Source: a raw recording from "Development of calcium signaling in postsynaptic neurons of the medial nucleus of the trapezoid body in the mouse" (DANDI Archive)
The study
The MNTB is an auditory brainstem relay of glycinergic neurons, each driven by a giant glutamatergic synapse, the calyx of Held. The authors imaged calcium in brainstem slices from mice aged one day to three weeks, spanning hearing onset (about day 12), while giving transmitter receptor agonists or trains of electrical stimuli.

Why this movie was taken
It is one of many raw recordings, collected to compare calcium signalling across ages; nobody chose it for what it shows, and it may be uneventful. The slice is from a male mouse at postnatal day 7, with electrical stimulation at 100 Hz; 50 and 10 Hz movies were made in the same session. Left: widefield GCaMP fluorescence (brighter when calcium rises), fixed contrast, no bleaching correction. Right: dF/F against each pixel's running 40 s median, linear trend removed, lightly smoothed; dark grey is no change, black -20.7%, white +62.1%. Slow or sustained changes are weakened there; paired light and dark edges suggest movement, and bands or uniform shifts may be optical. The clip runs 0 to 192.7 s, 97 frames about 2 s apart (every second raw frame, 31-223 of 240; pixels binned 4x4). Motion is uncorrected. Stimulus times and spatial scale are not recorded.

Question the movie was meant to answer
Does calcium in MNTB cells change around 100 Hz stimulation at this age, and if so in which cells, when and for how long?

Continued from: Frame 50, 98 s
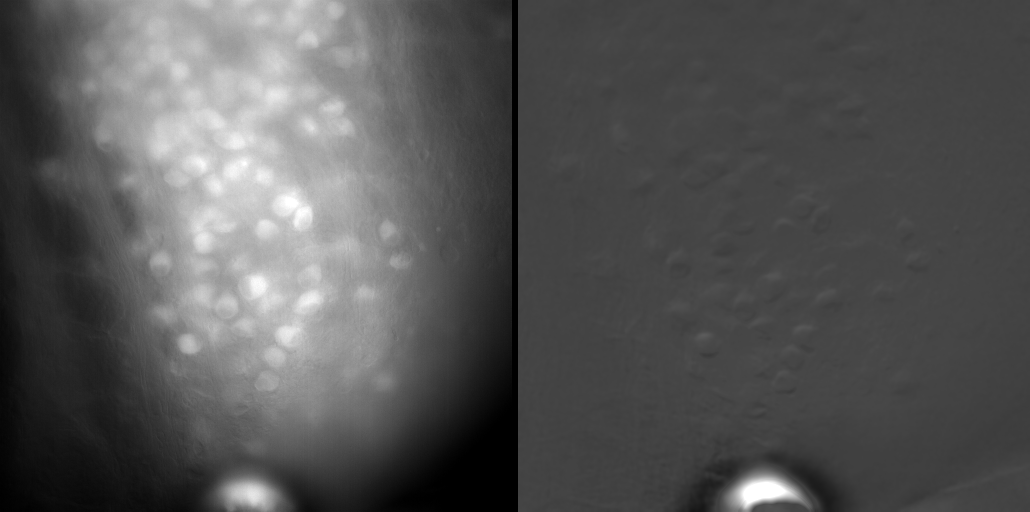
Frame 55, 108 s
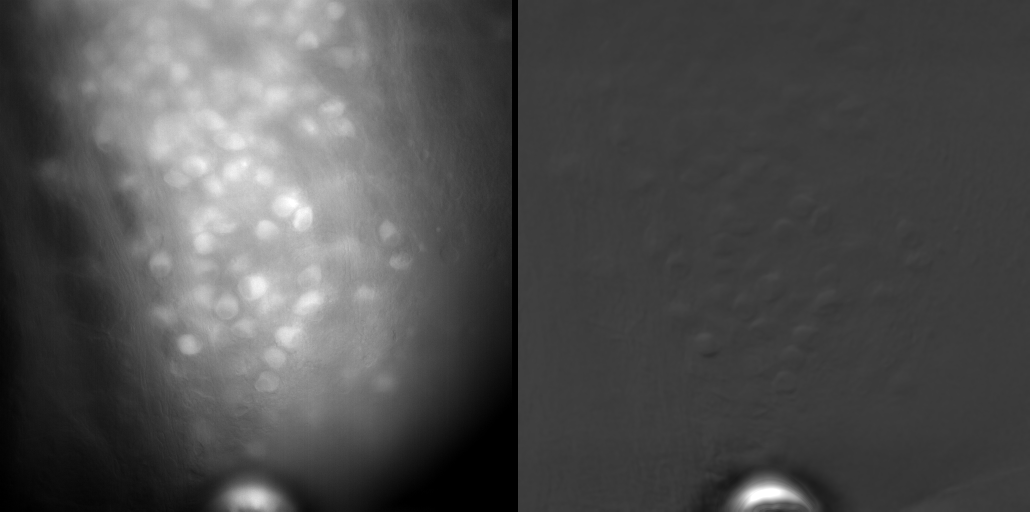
The principal neurons finish clearing most of the evoked calcium, but some keep a raised level. The shared haze is nearly gone by about 102 s outside the nucleus, roughly 10 s after it began, and the tract-side neuron falls from about 5% at 100 s to 2 or 3% by 108 s. In contrast, several mid-nucleus somata and the round soma at the lower edge stay about 6 to 9% above their level just before the rise, through 108 s. They were fresh risers at the time of the train, so slow loading of the kind seen earlier may be added to any evoked calcium, and the two cannot be separated.

Over this, the slice sits slightly displaced while the rounded body changes little at the lower margin. Somata across the lower and middle nucleus keep a light edge on the side away from the body and a dark edge facing it, fading at 100 s, clearest at 104 to 106 s and weakening by 108 s. This common polarity is tissue wobble. The partly filled look of the round lower soma at 104 to 106 s is wobble on top of a real, lasting brightening, which remains after movement is allowed for. The dF/F background darkens slightly by 108 s over cells and sparse tissue alike, probably optically.

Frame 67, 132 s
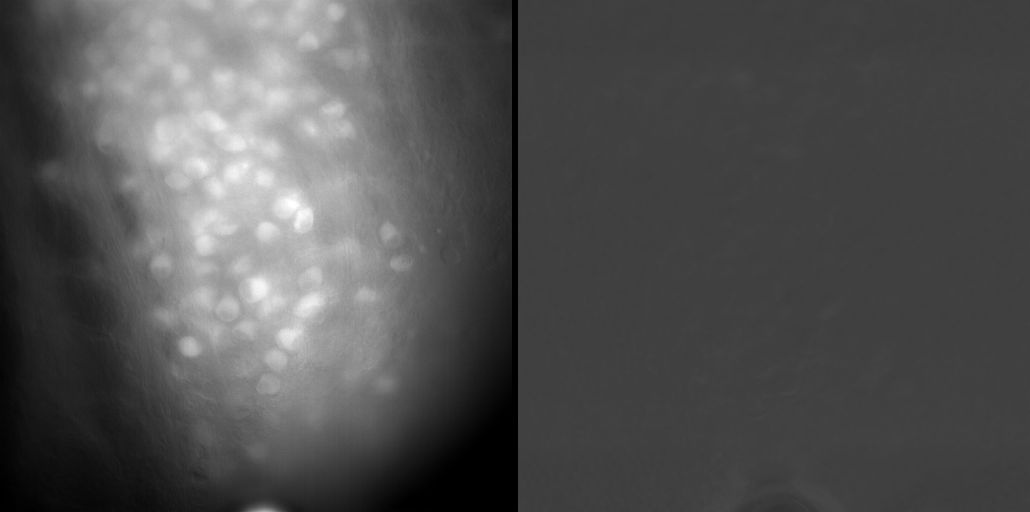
The principal neurons show no second shared rise through 132 s, but slow single-cell rises resume. A soma near the top of the nucleus gains about 5% relative to its surroundings between 110 and 128 s, another in the upper nucleus gains about 4% by about 120 s, and a third starts more gradually. Neighbours do not follow, and dF/F barely shows these gains because its running median absorbs them. The mid-nucleus somata that stayed raised after the evoked response remain raised. This again looks like calcium climbing in one cell at a time rather than calyceal drive.

Meanwhile the rounded body withdraws to a sliver at the lower margin over about 20 s, and the lower somata shift slightly back toward it. The slice may have been pushed by the body, directly or through the bath, but it moved as far before the body arrived, so that is not certain. The paired edges on somata are gone by 112 s, return faintly at 120 to 128 s and are almost absent by 132 s. The dark bands at both ends at 124 s again ignore cells and are gone by 128 s.

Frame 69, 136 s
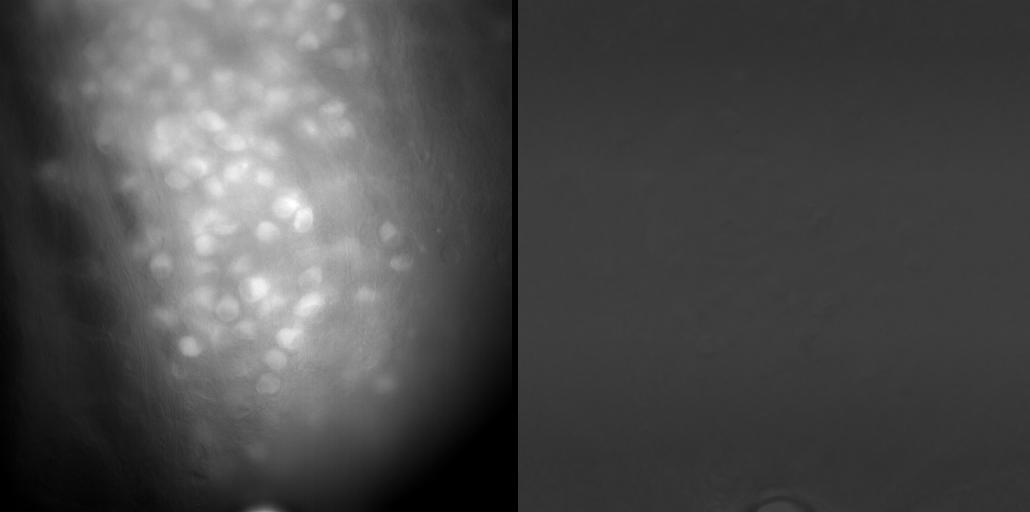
The principal neurons show no shared response through 136 s, but two are climbing on their own. A soma in the upper nucleus and another near the brightest lower-middle cell each gain about 1.5% relative to their surroundings between 132 and 136 s, without their neighbours. These are early parts of slow rises, too gradual and isolated to be a response to a train.

At 134 s several somata in the middle and lower nucleus gain faint paired edges, light on the side away from the rounded body and dark on the side facing it, and these are weaker by 136 s. That polarity fits a small tissue wobble rather than calcium entering through driven calyces. The body's sliver at the lower margin is almost gone by 136 s, while its dark dF/F patch fades to a thin outline as the running median catches up.

The ends of the field brighten slightly at 134 s and darken at 136 s across cells and sparse tissue alike, so this remains optical rather than a fall in neuronal calcium.

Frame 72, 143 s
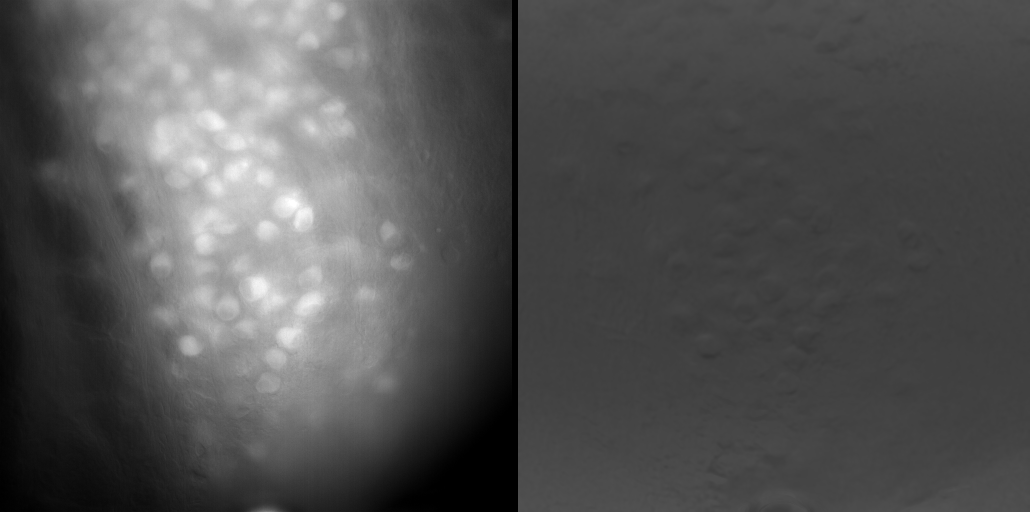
The principal neurons show no shared calcium rise through 143 s; two single somata keep climbing while the slice shifts again. The upper-nucleus soma and the one near the brightest lower-middle cell each gain a further 2% or so relative to their surroundings after 136 s, with neighbours unchanged, so slow cell-specific loading continues.

At 139 s only faint edges are present, but by 141 s somata through most of the nucleus carry a light edge on the side away from the rounded body and a dark edge facing it, and these are sharper at 143 s. Fibres beyond the upper nucleus and cell-poor tissue near the lower margin gain similar edges, so the displacement involves the whole slice rather than cells with driven calyces.

The body's visible sliver barely changes while the tissue moves, which weakens the view that its pressing caused all the earlier shifts. Bath flow or stage drift could probably move the slice on its own.

The ends of the field brighten at 143 s over cells and sparse tissue alike, matching the earlier optical flicker. A weak response could hide beneath these edges, but a shared rise like that at 92 to 96 s should not.

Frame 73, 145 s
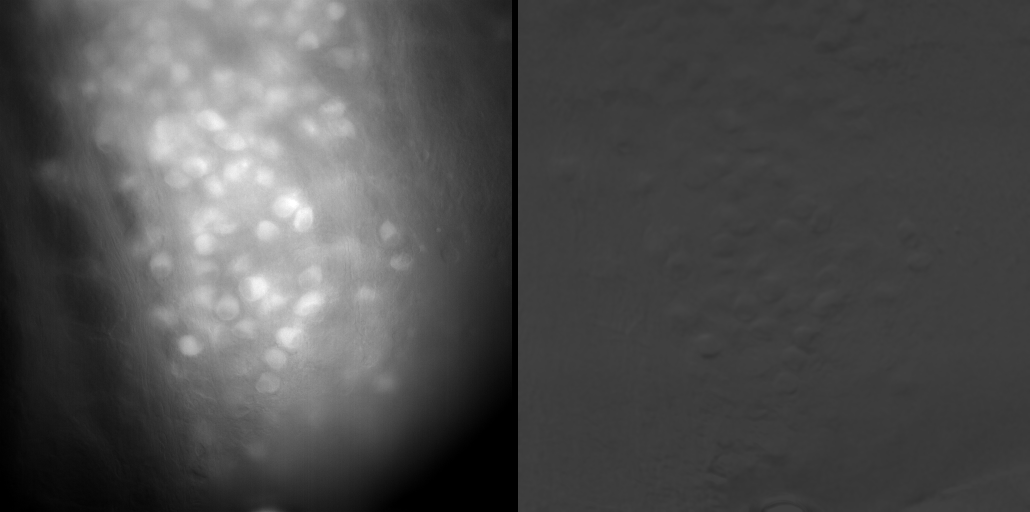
The principal neurons show no calcium rise between 143 and 145 s, and the slice simply holds its displaced position. The same somata keep a light edge on the side away from the rounded body and a dark edge facing it, with no cell body filling in and no change in raw somatic brightness. A 100 Hz train through the calyces should have added calcium throughout the cytoplasm of the driven cells, and GCaMP would then decay. Edges that stay nearly constant across 2 s instead fit tissue resting slightly off its median position. A few mid-nucleus somata, including the bright neighbouring pair, show their edges a little more clearly, probably from a small further shift.

The lift at the ends of the field is gone within one step, leaving no soma or fibre brighter, so it remains optical. The rounded body's sliver is slightly smaller, without any matching relaxation of the somata, which again suggests its pressure is not the only thing moving the slice.

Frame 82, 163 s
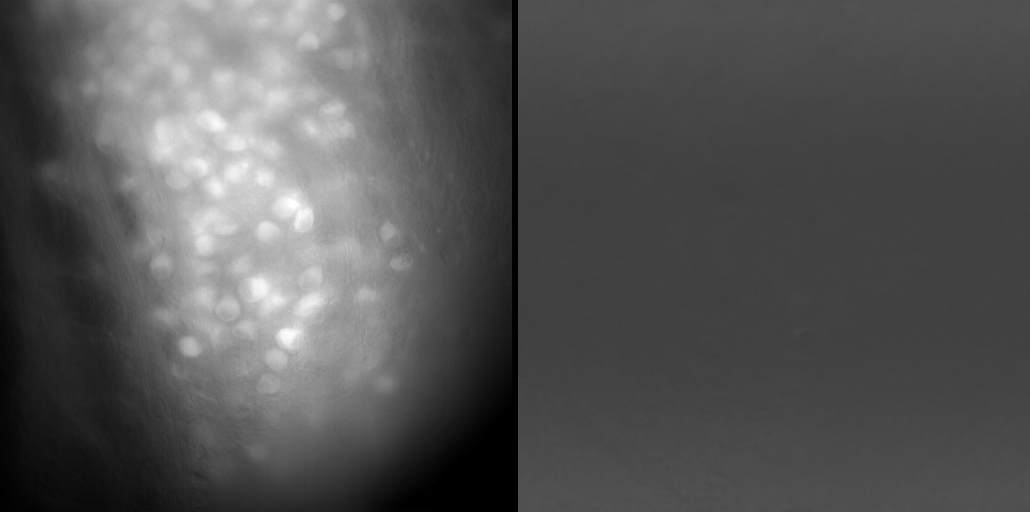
The principal neurons show no shared calcium rise through 163 s, but one bright soma in the lower-middle of the nucleus begins the clearest slow rise since the evoked response. It starts near 151 s and by 163 s is about 6% brighter relative to its surroundings, plainly so in the raw fluorescence. The dF/F shows only a faint mark because the running median is following it. Its neighbours stay flat, so calcium is probably climbing in that cell alone, over some 12 s, which is too slow and too isolated for a calyceal train.

The slice meanwhile swings back the other way and settles. The edges of 145 s are gone by 149 s. By 157 s somata across the nucleus carry edges of reversed polarity, dark on the side away from the lower margin and light on the side facing it, and these nearly vanish by 163 s. Calcium cannot reverse sides within many cells together, so the tissue moved briefly toward the lower margin. The rounded body had already left view by about 149 s, so bath flow or stage drift is likelier than a release of pressure.

The lift at both ends of the field again ignores cells, so it remains optical.

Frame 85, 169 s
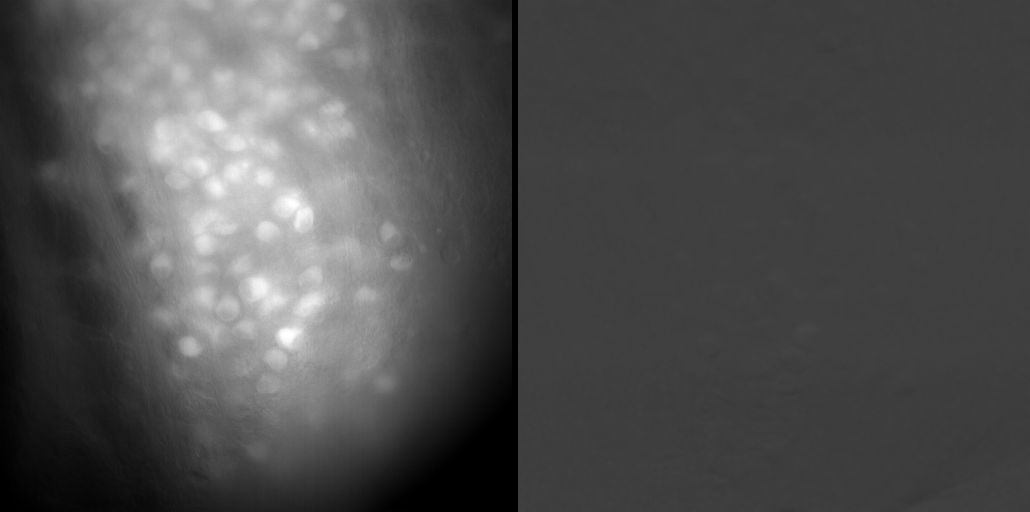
The bright soma in the lower-middle of the nucleus completes its slow rise and is now about 8% brighter relative to its surroundings than it was at 149 s, making it the brightest cell of that region in raw fluorescence. Its dF/F mark is only a thin edge at 163 to 165 s and looks more like a filled patch by 169 s. A second soma, further up on the other side of the nucleus, has started to follow separately, by about 2% between 163 and 169 s.

Rises of this size in scattered single cells over 10 to 20 s are too slow and isolated for a 100 Hz train through the calyces. A slight movement or focus change across a steeply bright cell is less likely, because the rise remains once movement is allowed for and adjacent cells do not show it. Slow calcium loading, from spontaneous activity, stores or failing clearance, fits better, though the movie cannot tell which.

The lift at both ends of the field disappears at 165 s, returns at 167 s and is gone at 169 s without any somatic response, so it remains optical.

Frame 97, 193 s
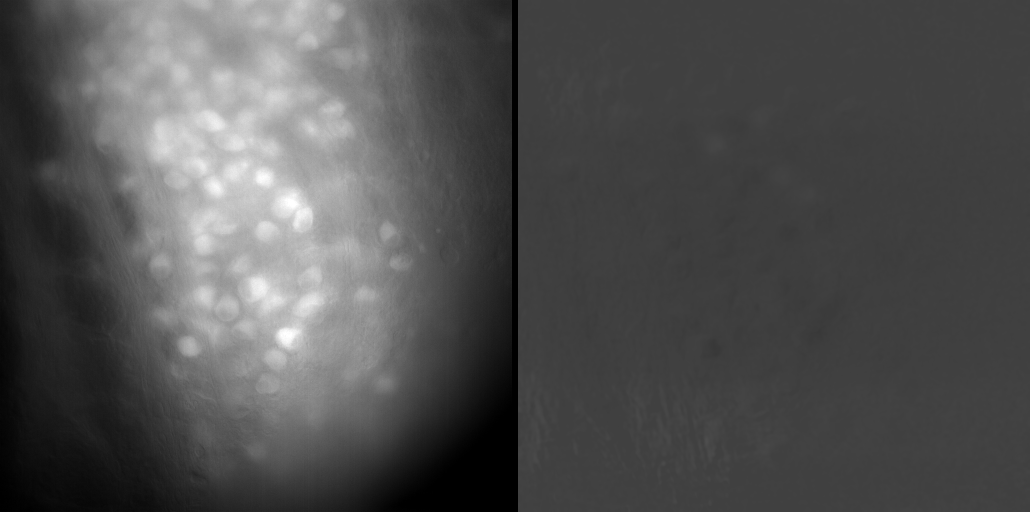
The principal neurons end the recording with slow, separate rises and no second shared response. The bright lower-middle soma holds its new level to 193 s; its dF/F mark fades only because the running median catches up. One soma across the lower nucleus gains about 3% more relative to its surroundings by 180 s and then levels off. A mid-nucleus soma climbs by about 6% from 171 to 193 s, and another higher up brightens only in the last few seconds. These are the cells that lighten in dF/F. The round lower soma that had risen before and during the evoked response is now dimming slowly, as several earlier risers have done. At 177 s somata and fibres gain edges together, which vanish by 181 s, fitting another brief tissue shift.

Across the movie, calcium does change, in two ways. A shared rise of roughly 6 to 9% begins between 90 and 92 s, peaks at 94 to 96 s and is mostly cleared by about 102 s, probably the response to the 100 Hz train. Separately, more than twenty somata brighten one at a time by about 3 to 9% and decline over a minute or more. The train's time is not recorded, and the haze prevents a full count of driven cells.

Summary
MNTB principal neurons normally receive powerful glutamatergic drive, each through a calyx of Held. At P7, a 100 Hz train should admit calcium through NMDA receptors and voltage-gated channels, after which pumps, exchangers and stores restore rest. One shared rise of that kind appears. Between 90 and 92 s fluorescence steps up over the whole nucleus, reaches about 6 to 7% there and 9% in the tissue just below by 94 to 96 s, and is mostly gone by about 102 s. Two neurons toward the fibre tract fill above this haze and then decay with it; several mid- and lower-nucleus somata rise further and stay raised. Quite separately, more than twenty somata brighten one at a time through the recording, each by about 3 to 9% over 10 to 20 s or more, and then decline over a minute or longer. The running median hides most of this in dF/F. The slice also shifted around 48 to 50, 62 to 74, 84 to 108, 141 to 145, 157 and 177 s, and a rounded body was in view from 96 s until about 147 s. Bands at the ends of the field recurred throughout, indifferent to cells and fibres, and were probably optical.

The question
The movie answers it partly. Calcium does change, most likely because of the train: the only fast shared rise begins at 90 to 92 s, and in other recordings of this study, from a second P7 slice and a P14 slice, a similar rise starts at the same time in the clip. The stimulus time is not stored, so this is an inference. The rise lasts roughly 10 s overall. About eight somata clearly exceed the haze; the two toward the tract recover within several seconds to about ten, while the others stay up beyond 108 s, some having begun to rise before the train. Which other cells take part cannot be told, because out-of-focus cells and fibres overlap them. Several of the brightest somata rise no more than their surroundings, so they probably respond weakly or not at all. Frames 2 s apart cannot time the onset more finely.

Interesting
1. Single somata brighten one after another, while most neighbours stay flat. Many more rise than fall abruptly, sharpness stays steady, and the rises remain after movement is allowed for, so focus is an unlikely cause. Calcium loading from spontaneous activity, stores or slice stress is probable; sensor build-up or a light effect could compete. Confidence is moderate that the change is cellular, low on cause; test with a calcium-insensitive marker, tetrodotoxin and lower illumination.

2. Somata that had already brightened seem to add little during the shared rise. In neonatal cortical slices, calcium-overloaded neurons filled with GCaMP did not join stimulus-evoked activity (PMC11232372), and some somata here look filled rather than rimmed. Confidence is low; test with confocal imaging, a viability dye and patch recordings.

3. The shared rise is proportionally largest just below the nucleus and fades faster there than within it. That could be fibres or neuropil clearing calcium sooner than somata, or scattered light from deeper cells. Confidence is low to moderate; test with faster optical sectioning and glutamate receptor blockers.

